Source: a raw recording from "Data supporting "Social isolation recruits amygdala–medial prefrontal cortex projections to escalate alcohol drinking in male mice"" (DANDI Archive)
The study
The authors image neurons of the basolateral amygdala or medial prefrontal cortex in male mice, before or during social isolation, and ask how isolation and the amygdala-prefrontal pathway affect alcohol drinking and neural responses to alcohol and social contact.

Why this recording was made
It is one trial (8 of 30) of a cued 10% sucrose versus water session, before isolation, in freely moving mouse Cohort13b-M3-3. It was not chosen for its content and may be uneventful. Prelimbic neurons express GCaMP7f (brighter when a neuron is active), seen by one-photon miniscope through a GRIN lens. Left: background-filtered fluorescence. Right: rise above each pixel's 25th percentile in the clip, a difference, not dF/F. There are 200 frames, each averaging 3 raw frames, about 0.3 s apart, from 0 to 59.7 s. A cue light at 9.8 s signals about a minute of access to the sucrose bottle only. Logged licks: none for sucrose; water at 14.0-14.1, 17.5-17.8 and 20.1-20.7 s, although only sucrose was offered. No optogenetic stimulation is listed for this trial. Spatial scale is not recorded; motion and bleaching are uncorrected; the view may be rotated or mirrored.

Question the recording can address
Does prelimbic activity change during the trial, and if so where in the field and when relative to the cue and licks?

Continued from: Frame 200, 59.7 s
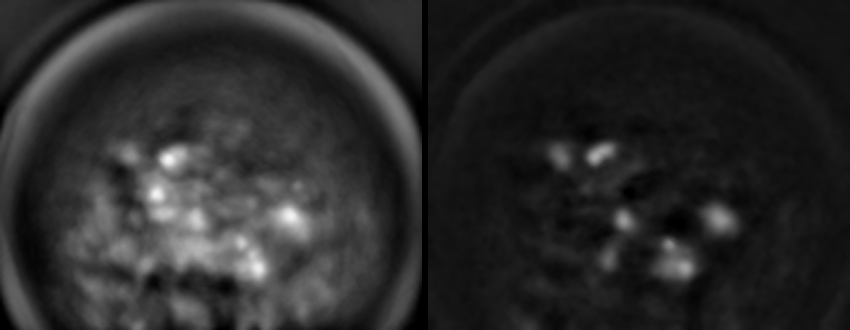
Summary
Prelimbic neurons interact through local excitation and inhibition and long-range input. Their spikes admit calcium, which brightens GCaMP7f, and the signal fades as calcium is cleared. In this trial, a few neurons were active at any moment, and membership shifted over seconds, with roughly one new rise per second across the field. Several sources were already active at 0.0 s. One neuron climbed strongly from 6.6 s, peaked near 9.0 s and was fading before the 9.8 s cue. A staggered set followed, including a flank cell that first rose at 9.9 s. That same cell renewed its activity at 14.7 s, rose to about 18.9 s, stayed bright across the later water-lick bouts and was dimming from about 22 s. New groups then appeared near 28-29 s, 34 s and 38.7 s, and single neurons dominated around 39, 44, 50 and 56.7 s. Several sources remained active at 59.7 s. Rises of 1-2 s probably reflect repeated firing. Declines took about 3-5 s to halve in most cells, so tapering firing and slow calcium clearance cannot be told apart. Tissue displacement made some faint or elongated signals uncertain.

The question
The movie answers this partly. Prelimbic activity clearly changes, in scattered single neurons and small groups rather than across the field. Much of it does not follow logged events: sources are active at 0.0 s, one neuron rises from 6.6 to 8.4 s before the cue, and new cells are recruited near 28, 34, 38.7, 47 and 55 s, long after the last lick. The best cue-response candidate is the flank cell beside the fading 8.4 s cell, which first brightens at 9.9 s and builds to 11.7 s. The same cell is bright through the lick period, and at least five sources rise within about 1.5 s of the first lick. However, a central source also rises before the 17.5 s lick, and two others before the 20.1 s lick. With new rises this frequent, such coincidences are expected. One trial, with no logged sucrose licks and uncorrected motion, cannot show that any is event-driven.

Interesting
1. The flank cell rose just after the cue, again just after the first lick, and stayed bright across both later bouts. It may follow a behavioural state, such as engagement at the spout, rather than each event. Its timing is well supported, though clipping hides its peak and slow clearance may prolong it; its meaning is a guess. Aligning motion-corrected traces to video, cue and licks across all 30 trials would test it.

2. Some sites are reused: the upper flank source is active at 0-3.3, 28.5 and 59.4 s, the broad opposite-flank source at 4.8, 45.9, 52.5 and 58.2 s, and the small, sharp source at 5.7, 40 and 54.9 s. Ensembles may re-form from the same neurons. I am fairly confident about the sites, less about cell identity, since sources overlap. Source extraction and comparison with time-shuffled activity would test it.

3. Several separate sources rose within about 0.3 s at 34 s and again at 38.7 s, and most persisted for seconds. Shared input could recruit them, but groups this large also arise by chance when each source's rises are shifted independently in time, so my confidence is low. Testing whether the same cells coactivate across trials, then recording or silencing amygdala input, would help.

